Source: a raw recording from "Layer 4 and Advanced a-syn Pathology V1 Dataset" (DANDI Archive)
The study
Alpha-synuclein preformed fibrils, which seed Lewy-like aggregates, were injected into mouse primary visual cortex (V1), and neuronal calcium was later imaged there in vivo. The collection follows layer 4 activity at 3-6 months (Scnn1a-Cre:GCaMP8s mice) and an advanced stage at 11-13 months (Thy1-jRGECO1a mice).

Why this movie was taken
It is one of many runs, a spontaneous-activity run in a live Thy1-jRGECO1a mouse 12 months after injection; the file does not say whether the mouse got fibrils or was a control. Two-photon imaging of jRGECO1a, a red calcium indicator in excitatory neurons that brightens when they fire; it does not label aggregates. Left: fluorescence, fixed contrast. Right: same field, dF/F above each pixel's 30th percentile in the clip, black 0% to white +22%; speckle is noise, embossed edges are tissue motion. No stimulus is stated. The clip is 59.6 s (150 frames, 0.4 s apart), an excerpt of raw frames 506-1105 of 3000 taken at 10 Hz, four averaged per frame, rigidly aligned and smoothed in time and space, so brief events are blurred. No bleaching correction. Scale and depth not given; the picture may be rotated or mirrored.

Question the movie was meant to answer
Which parts of the field, if any, change in brightness during spontaneous activity, when, and are changes isolated or shared?

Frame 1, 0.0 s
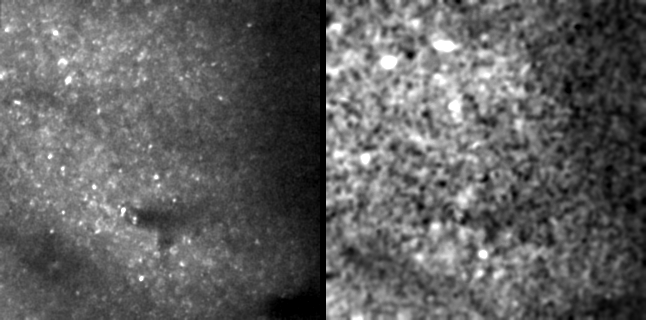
Excitatory neurons in the visual cortex of a living, aged mouse are being recorded as they fire on their own, without any stated stimulus. Each spike opens voltage-gated calcium channels; calcium binds jRGECO1a, which brightens within tens of milliseconds and, in other Thy1-jRGECO1a mice, loses half its response within 110-180 ms of the last peak [PMC6181368]. Recurrent and long-range inputs, together with arousal, normally determine whether cells fire singly or together. Alpha-synuclein aggregates could disturb this by damaging synapses or altering excitability, but this mouse's treatment is unknown and aggregates are unlabelled, so the run can show activity patterns, not their cause.

At the start, a few cells stand out above a tissue-wide lift. About five compact patches exceed the speckle, two of them strongest and near each other; these are probably cell bodies or thick dendrites with raised calcium. The neuropil between them is also about 12% above its own baseline, in dim as well as well-lit tissue, which may be shared input or slow drift in brightness; one frame cannot separate these. In the fluorescence, neuropil forms a mottled felt, and blood vessels probably cast the dark, branching shadow. The small bright puncta mostly do not match the active patches, so many may be indicator held in lysosomes, as described for these mouse lines [PMC6181368], or age-related lipofuscin.

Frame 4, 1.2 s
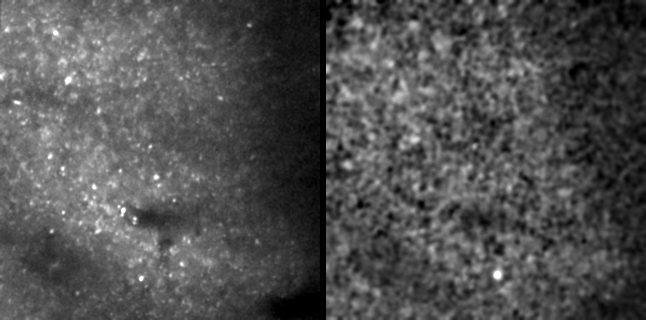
Most of the neurons active at the start are ending their calcium transients, and one further cell has its transient later. The four patches in the half of the field away from the vessel shadow hold at 0.4 s. By 0.8 s two are almost lost in the speckle and the strongest pair has shrunk, and by 1.2 s all four are near baseline. Firing has probably stopped or slowed, letting pumps and exchangers clear calcium. Past the vessel shadow, a neighbour of the fifth patch brightens by 0.4 s, outlasts it and is alone at 1.2 s, so these cells overlap without sharing one time course.

The neuropil lift also subsides, from about 12% to 8% above baseline within the same 1.2 s, too fast for bleaching. That favours waning shared input, though a small shift in focal depth could contribute.

One of the bright bodies in the fluorescence, at one of the two strongest patches, dims with its transient, so it is an active cell or process. Most other puncta stay steady, as stored indicator or lipofuscin would.

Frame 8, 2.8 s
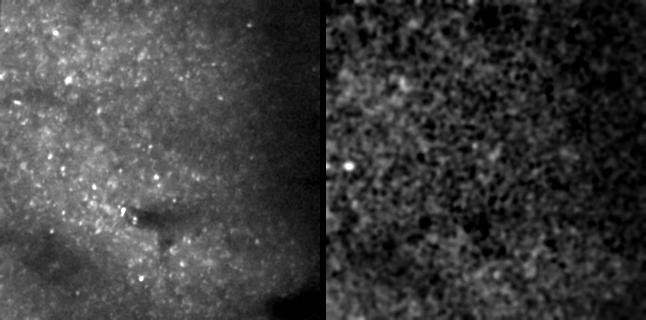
A second small group of neurons becomes active as the later-firing cell past the vessel shadow recovers, so activity passes among scattered cells rather than sweeping the field. One compact cell or process near the field edge brightens by 1.6 s and is still strong at 2.8 s. Because this indicator normally loses half its signal in under 0.2 s in these mice [PMC6181368], so long a plateau suggests repeated spikes replenishing calcium, although smoothing stretches it. Over the same period, a touching pair elsewhere rises together, is clearest at 2.0-2.4 s and then fades, one member almost disappearing. They could be neighbouring cells with common input, or a soma and dendrite of one neuron. A weaker patch between the pair and the vessel shadow is clear only at 2.0-2.4 s.

The cell past the shadow dims stepwise and is lost by 2.8 s, as calcium clearance would predict.

The neuropil keeps dimming while these cells are active, so they are not following it. Since the start the tissue has lost about 8%, yet the steady puncta keep their own light to within about 2%. Weaker illumination or more blood overhead would have dimmed the puncta as well, and a focal shift would probably have changed them, so falling neuropil calcium from waning shared input is the likelier cause. The vessel shadow darkens too, as expected if it still collects light from the tissue around it.

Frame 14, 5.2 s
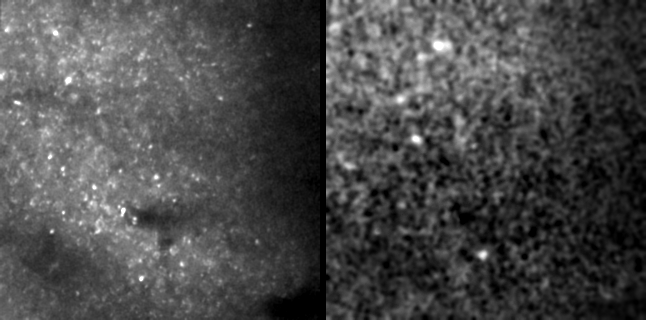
Activity moves on, partly to new neurons and partly back to cells that had already fired, and by 5.2 s several are active together. The edge cell fades after 2.8 s and is lost by 3.6 s, as its calcium is cleared. Another compact cell or process is strong at 3.6-4.0 s, then declines. A second starts at 4.4 s and stays bright to 5.2 s, while a broader, double patch builds from 4.8 s; this is one of the two strongest sites of the opening frame. At 5.2 s the cell past the vessel shadow that was active at the start, not its later-firing neighbour, also fires again abruptly. The edge cell faintly brightens from 4.8 s, probably a second, smaller burst.

Staggered onsets argue against one synchronous volley, but the late overlap could reflect a shared rise in network drive or arousal.

The neuropil on the far side of the vessel shadow brightens in two steps, dipping near 4.4 s and reaching about 10% above baseline at 5.2 s, while tissue past the shadow stays near 2-5%. The puncta move by only a small fraction of a cell's width, so regional shared input is likelier than lateral movement, though a change in depth cannot be excluded. The compact transients remain the firmer evidence of firing.

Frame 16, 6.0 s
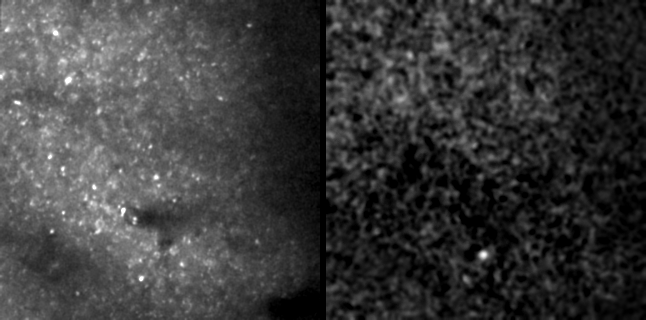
The late burst of activity ends across most of the field, while the cell past the vessel shadow keeps its calcium high. The double patch and two compact neighbours weaken by 5.6 s, one of them sharply, and little of them rises above the speckle at 6.0 s; the edge cell's weak second rise also fades. Their onsets were staggered, but their declines overlap, so they may have lost a common drive, with pumps and exchangers then clearing calcium at similar rates. The remaining cell stays bright throughout, probably sustained by repeated spikes, so it does not follow the group.

The neuropil dims over the same interval, especially in the half holding the fading cells. Less shared synaptic input could explain both. The tissue loses about 3% while the steady puncta keep their own light, which argues against weaker illumination or more blood overhead; a small focal change is harder to exclude. Because the patches lose contrast against their own surroundings, general dimming alone cannot account for their decline.

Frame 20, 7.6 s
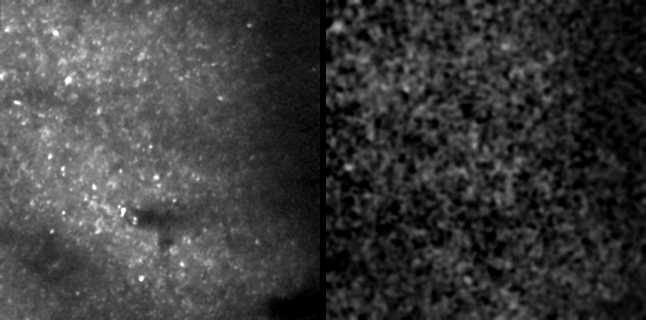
Activity returns to the edge cell while the cell past the vessel shadow falls silent, and the field as a whole does not rise. The cell past the shadow keeps its calcium high through 6.8 s, then vanishes into the speckle by 7.2 s. That fall is no faster than this indicator allows, since its response halves in under 0.2 s in these mice [PMC6181368]; firing has probably stopped abruptly.

Before it ends, the edge cell in the opposite half of the field begins to brighten at 6.4 s, is strong at 6.8-7.2 s and is fading by 7.6 s. This is its third rise, after the plateau around 2.8 s and the weak one near 4.8 s, so one neuron is bursting intermittently every two to four seconds. Two weaker patches far from it are faint at 6.8 s, clearest at 7.2 s and declining at 7.6 s. These three overlap and may share some drive, but their different onsets and strengths do not show a synchronous volley.

The neuropil dims at 7.2 s, just as these patches stand out, and partly recovers by 7.6 s. Their rise therefore is not spillover from a general brightening.

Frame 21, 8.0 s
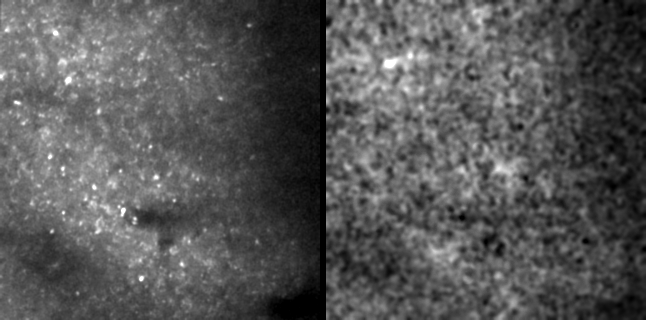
The network shifts from scattered firing to a broad rise within one 0.4 s step, with one cell or process responding far more strongly than its surroundings. It was indistinguishable from neuropil at 7.6 s and is now also visible as a brighter body in the raw fluorescence, so rapid spiking has probably loaded it with calcium. It is one of the two strongest cells of the opening frame, firing again after about seven seconds. The smaller spot beside it is the cell that was strong on its own at 3.6-4.0 s, so it is probably a neighbour sharing input now, not a dendrite of the same neuron. Two diffuse patches far from this pair brighten too, perhaps local neuropil or out-of-focus cells. The patches fading at 7.6 s are now mostly lost.

The neuropil brightens across the whole field, by about 6% in one step and by nearly as much within the large vessel shadow. A shared volley of synaptic input, perhaps with arousal, would fit. The steady puncta gain only about 2% of their own light while tissue gains over 7% by the peak of the rise, so brighter illumination or less blood overhead is unlikely; some change in depth may still add to it.

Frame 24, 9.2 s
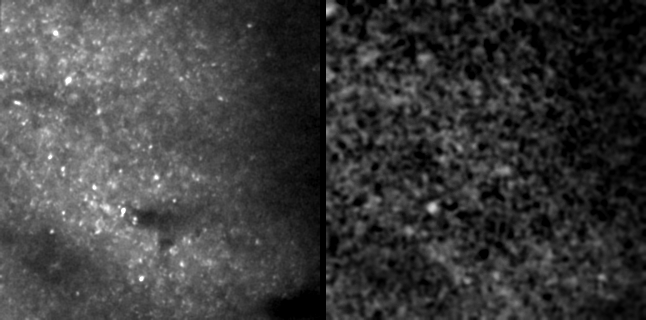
The shared rise peaks and then collapses, while individual neurons join and leave it at different times. At 8.4 s the neuropil is nearly 12% above baseline, as high as at the start; the strong cell from 8.0 s is still active, and the two diffuse patches have strengthened. Two more compact cells or processes now appear. One, far from the strong cell, is the later-firing neighbour past the vessel shadow, silent since 2.8 s; it is bright at once, holds at 8.8 s and is lost by 9.2 s. The other, beside the small vessel branch, peaks at 8.8 s, when it also shows in the raw fluorescence, and is still fading at 9.2 s. The strong cell has already dropped close to baseline by 8.8 s.

A brief rise in network drive probably recruited these cells, each firing for its own duration before calcium was cleared. The neuropil falls steeply by 9.2 s, even in the dimmest tissue. The steady puncta do not fall with it, so illumination or blood overhead is an unlikely cause and ebbing synaptic input a likelier one. The staggered compact transients remain the more direct evidence of firing.

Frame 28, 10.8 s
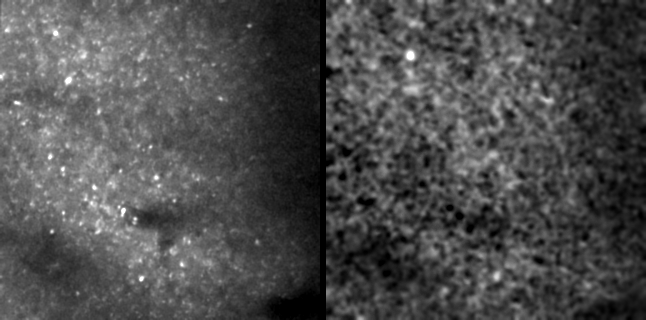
Two neurons fire one after the other while the network goes from its quietest level so far back toward a broad rise. The cell beside the small vessel branch is lost by 9.6 s, as its calcium is cleared. Another compact cell or process appears in the same step, is strong through 10.0 s, then drops sharply by 10.4 s. A weaker patch follows a similar course, perhaps sharing some input. The neuropil is at its dimmest at 10.0 s, so these cells are active without a general brightening.

As the first fades, the cell that was strong at 3.6-4.0 s fires again: it brightens at 10.4 s and strengthens by 10.8 s, when it also shows faintly in the raw fluorescence, probably from continuing spikes. In the opposite part of the field, the later-firing neighbour past the vessel shadow rises weakly with it. The same few cells are being reused, each on its own schedule.

The neuropil brightens with them by about 5%, while the steady puncta keep their own light, which suggests returning shared input. A curved rim grows beside one punctum as the tissue drifts sideways by a small fraction of a cell's width; that explains the rim, not the rise.

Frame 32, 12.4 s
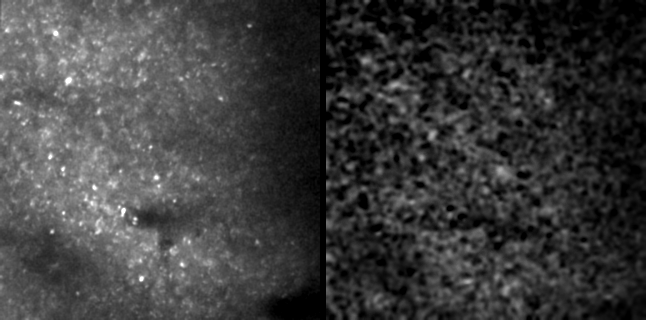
Activity passes from one strongly firing neuron to a small, overlapping group as the broad rise ebbs. The cell bright at 10.8 s holds at 11.2 s, weakens at 11.6 s and is lost by 12.0 s, as expected if spiking stops and calcium is cleared. Meanwhile a compact cell or process in the middle of the better-lit tissue starts faintly at 11.2 s and is strong at 11.6-12.0 s. By 12.4 s it is weaker but still about 13% above its own surroundings, so its calcium has not been cleared. A broader patch nearby overlaps it and fades slowly. An elongated patch, perhaps a dendrite or obliquely cut soma, appears at 11.6 s and peaks at 12.0 s, when another small site joins and the edge cell is faintly raised.

Their staggered onsets suggest separate firing under some common drive. The neuropil is bright at 11.2 s and then falls, yet several sites strengthen during the fall, so they do not simply mirror it. By 12.4 s the neuropil away from the small vessel branch is down to 2-3% above baseline while tissue around the branch stays near 5%. The drive may be waning regionally; nothing here separates that from a small change in depth.

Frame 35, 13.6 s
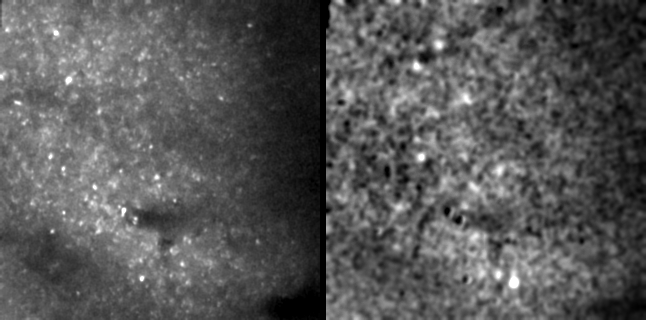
The network moves from a shallow trough into another broad rise, and one neuron that never fully recovered leads it. The tissue is dimmest at 12.4 s; by 12.8 s the half around the small vessel branch is already brightening while the other half is still falling. The leading cell is the mid-field one from 11.6-12.0 s: it stays raised through the trough, strengthens at 13.2 s with a weaker spot beside it, and stays strong at 13.6 s, so it is extending its own activity with a second burst. A second cell, far away near the small vessel branch, appears abruptly at 13.2 s and strengthens, with a smaller neighbour joining it. By 13.6 s two more compact sites and a weaker, elongated one have also appeared; one of the two is the double patch active at the start and at 5.2 s.

The order fits an increase in shared drive that recruits the others, although ordinary independent firing could give it too. The neuropil rise fits returning synaptic input. The tissue also slips sideways by a small fraction of a cell's width, which sharpens paired dark and bright edges around steady puncta and beside the vessel. A dark spot next to the two newest sites makes them less certain than the two that persist.

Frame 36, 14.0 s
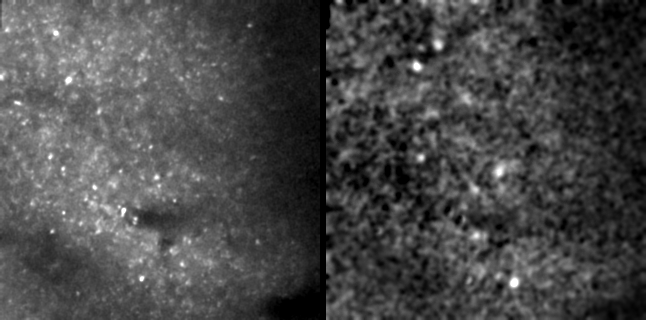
The broad rise passes its peak, but individual neurons do not follow it down together. The tissue drops by about a third, from 9% to 6% above baseline, and remains well above the earlier trough. The leading mid-field cell is slightly weaker, as expected if its spiking has slowed. The cell beyond the small vessel branch stays strong while its smaller neighbour nearly disappears, so the two probably are not one uniformly active structure. A faint site between the leading cell and the vessel branch strengthens into a clear patch, and another emerges beside the branch, probably from firing that outlasts or follows the shared input.

The two compact sites that appeared beside a dark spot at 13.6 s both persist, and one grows stronger while the neuropil around it darkens, which makes real calcium transients more likely. The elongated patch fades.

The neuropil dims unevenly, staying higher around the strong cell. Waning synaptic input would fit. The paired edges beside the vessel and a nearby punctum also change as the tissue shifts slightly sideways, but so small a shift cannot dim the whole field.

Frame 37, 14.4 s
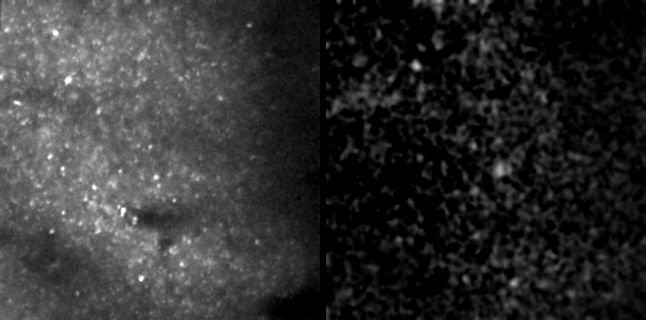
The network drops back into a quiet trough as most cells recruited by the last broad rise lose their calcium signal, the leading cell among them. The cell beyond the small vessel branch falls from one of the strongest sites almost to the speckle, and the patch beside the branch disappears. The mid-field cell that started first is down to a faint residue, so leading the rise did not mean outlasting it. The clearest sites now are two that joined late: one of the pair that appeared at 13.6 s, and the patch between the mid-field cell and the vessel branch. They probably keep residual spiking. The other member of the pair shrinks to a faint smear, so their time courses separate.

The neuropil falls to within about 1% of baseline across the field, including tissue in the vessel shadows, having stood at 9% only 0.8 s before. The steady puncta keep their own light through this fall, so weaker illumination or more blood overhead is unlikely and loss of shared synaptic drive is the better reading. The falling neuropil also lowers the cells' apparent brightness, so it exaggerates how fast they fade.

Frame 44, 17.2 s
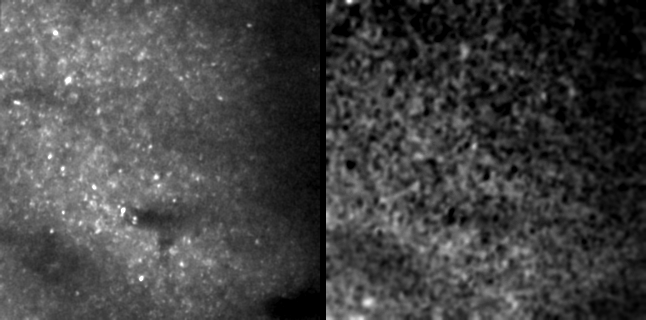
The network passes through its quietest trough yet, then recovers unevenly over about two seconds. Most tissue is at or below baseline at 14.8 s, where only the late-joining patch between the mid-field cell and the vessel branch still leaves a trace; it lingers to about 15.2 s. Two neighbouring cells or processes near the dimly lit edge are clear by 16.0 s, before the broad rise. One weakens at 16.4 s while the other stays clear, and both have nearly faded by 17.2 s, so they overlap without sharing one time course.

Between 14.4 and 15.2 s the tissue slips sideways as a block, by about a twentieth of the width of an active spot. That outlines puncta and vessel edges with paired bright and dark rims, so small bright marks then should not be read as firing.

The neuropil then brightens mainly toward and beyond the vessel shadow, to 8-9% by 17.2 s, while the opposite side stays near 3%. Regional synaptic input could do this; all parts of the field move together, so there is no sign of tilt, but a depth change cannot be excluded. Past the shadow, a compact pair emerges at 16.8 s and one site stands out at 17.2 s, probably firing. A thin oblique line also appears in the neuropil, perhaps a dendrite or axon with raised calcium, or one moving into focus.

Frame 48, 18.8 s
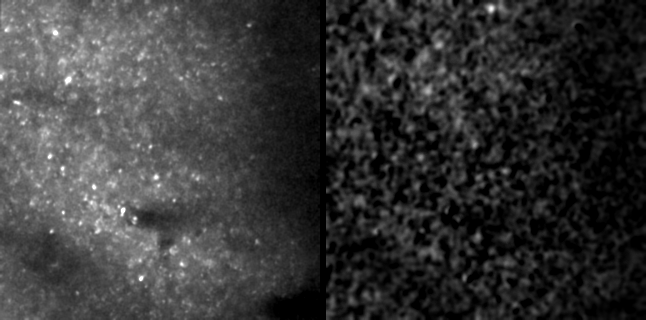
The broad rise peaks and collapses, and firing passes from the cell past the vessel shadow to a group in the opposite half of the field. The first cell stays strong at 17.6 s, weakens at 18.0 s and is lost by 18.4 s, as expected when calcium is cleared after spiking slows. At 18.0 s at least three separate compact cells or processes stand out together. One is the mid-field cell that led the rise near 13.2 s; it had been faintly raised since 16.8 s and now fires strongly again. They hold through 18.4 s although the neuropil is already falling, so their rise is probably real firing, perhaps recruited late by shared drive. By 18.8 s they have faded, most of them to traces, while another site has abruptly lit up at the field edge.

The neuropil's regional difference reverses: tissue that lagged at 17.2 s catches up by 17.6-18.0 s and is among the last to darken. Shared input reaching different parts of the tissue at different times would fit. Rims around steady puncta show a small sideways offset that is the same across the field, so they are not evidence of tilt; the cause stays open. The thin line fades by 18.0 s without resolving its cause.

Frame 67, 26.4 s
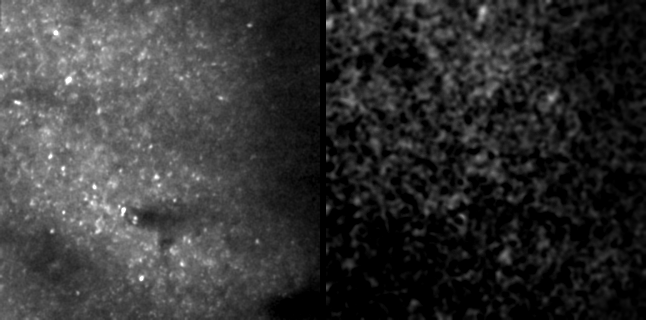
Known cells fire again and one new neighbour joins them. The mid-field cell and one of the strongest cells of the opening frame are both raised at 20.0 and 21.2 s and lost by 22.4 s, as firing stops and calcium is cleared. The cell past the vessel shadow, active at the start and at 5.2 s, then stays strong from 23.2 to 24.8 s; its own neighbour there fires briefly with it at 23.2 s. A larger patch on its other side rises from 24.4 s, dominates at 25.2 s and is only a trace by 26.4 s. Because the first of these cells fired earlier without the patch, they are probably separate neurons sharing some input, rather than parts of one dendrite. The patch stands out when the surrounding neuropil is almost at its darkest, so a general brightening cannot explain it.

The neuropil rises broadly at 20.4-20.8 s, falls by 22.0 s, rises again from 22.8 s and holds until 24.4 s, then collapses by 25.2 s. The steady puncta do not follow the last fall, which favours changing neuropil calcium. By 26.4 s it recovers mainly away from the vessel branch, the opposite of its pattern at 20.0 s; regional input could do this, and the cause is not settled.

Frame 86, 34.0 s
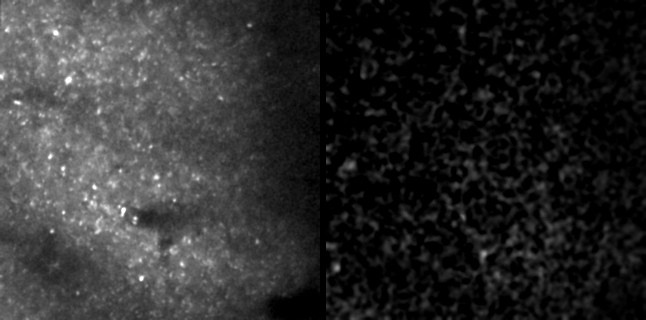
Familiar cells fire in small overlapping groups while the network as a whole stays mostly quiet. Three of them, all active earlier, rise together around 27.2-27.6 s, on a broad rise that peaks at 27.2 s and is already ebbing at 27.6 s. None is clear at 28.8 s, when diffuse patches rise far from the vessel branch. At about 30.0 s at least four cells are raised at once, including the cell past the vessel shadow, the mid-field cell and one of the strongest cells of the opening frame, although the neuropil is only about 2% above baseline. So a group can be active together without a large broad rise.

The longest activity comes from the cell past the vessel shadow. It peaks at 30.0 s, dips near 30.8 s, peaks again at 32.0 s, is back at baseline by 33.6 s and is already rising once more at 34.0 s. These are separate bursts, each cleared or nearly cleared, not one slow decay. A different cell, far away, is strongest at 32.8 s and lost by 34.0 s, so the two overlap without sharing a time course.

The neuropil seesaws by 1-3%: tissue away from the branch is brighter at 28.8 and 32.8 s, but darker than tissue near it at 30.4 and 34.0 s. All parts of the field keep the same position and the steady puncta do not seesaw with it, so regional input is at least as likely as tilt.

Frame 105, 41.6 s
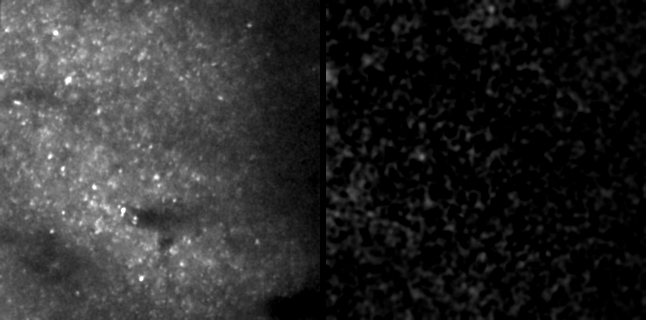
Activity appears first in scattered cells, then locally in one corner, and then in a spread-out group. At 34.4 s the cell past the vessel shadow peaks again with another at the edge of the same half, and both are lost by 36.0 s. In one corner, well away from the small vessel branch, three compact cells or processes are raised at 36.4 s; one remains clear at 37.6 s, when another at the field edge stands out.

At 38.8 s cells across the field are active at once: two near that corner, the mid-field cell and the second cell past the vessel shadow rise from about 38.4 s, peak together and are nearly gone by 39.6-40.0 s. The neuropil is at baseline, so no general brightening explains them. A common input to a few dispersed cells would fit, though chance overlap is possible. A bright cluster also lights the corner itself by 39.2 s and is nearly gone at 41.6 s; edge motion makes it less certain than the inner sites. Another site nearer the middle is active only at 40.4-40.8 s.

Tissue near the vessel branch is brighter than the corner half at 39.2 s but darkest at 40.4 s, continuing the small regional seesaw, whose cause remains open.

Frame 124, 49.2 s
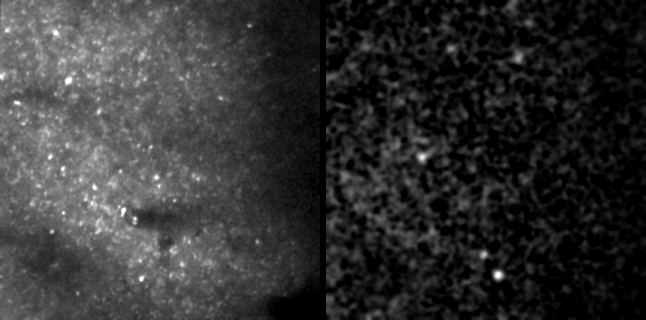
The network stays low until a broad rise at 49.2 s, while small groups of familiar cells come and go. The mid-field cell, faint at 41.6 s, is strong at 42.0-43.2 s with two weaker sites in the corner, and fades to a trace by 44.0 s as calcium is cleared. One of the strongest cells of the opening frame is raised from 43.6 s. It is joined at 45.6 s by the cell past the vessel shadow, which stands out against almost dark tissue and is lost by 46.8 s. At 46.0 s four cells near the corner are active together, then fade one by one; a single site is faint at 48.0 s.

Recruitment then comes in order: the second cell past the vessel shadow rises first, at 48.8 s, and at 49.2 s its neighbour and the mid-field cell join it, with two weaker sites far away. Shared drive may recruit them after separate firing, although chance overlap is possible.

The neuropil is very dark at 44.0 and 48.4 s. Part of that darkness is slow: the tissue has lost several percent since the start, as bleaching would produce. The late rise, about 6% within 0.8 s, is fast, is largest in one part of the better-lit tissue, and is not shared by the steady puncta, so returning synaptic input fits best.

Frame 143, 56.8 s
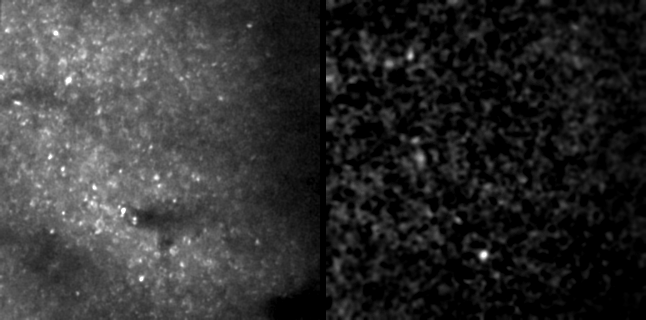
The same neurons are recruited again as the network recovers from two quiet troughs, but in different combinations. The two cells past the vessel shadow fade by 50.0 s, while the mid-field cell peaks only at 49.6 s and is a trace by 50.4 s, so cells recruited together do not share one time course. At 50.4 s the neuropil is still as bright as at 49.2 s, yet only diffuse patches stand out, so the cells do not track the broad signal. Most tissue is dark by 51.6 s.

Away from the vessel branch, one cell is active at 52.0-53.2 s, a second near it at 52.8-54.0 s and a third at 54.0-54.8 s. The first and third are both weak at 55.6 s and strengthen together at 56.0-56.8 s. Alternating and then joining suggests separately firing neurons with some common input, as these two have behaved before.

At 56.4-56.8 s the two cells that joined at 49.2 s are also active together, the mid-field one weaker and broader, the one by the branch strong, while the latter's neighbour stays nearly silent. These two have often fired apart, so the repeat is weak evidence of an ensemble. The neuropil peaks at 54.0 and 56.4 s, about the times when several cells are active.

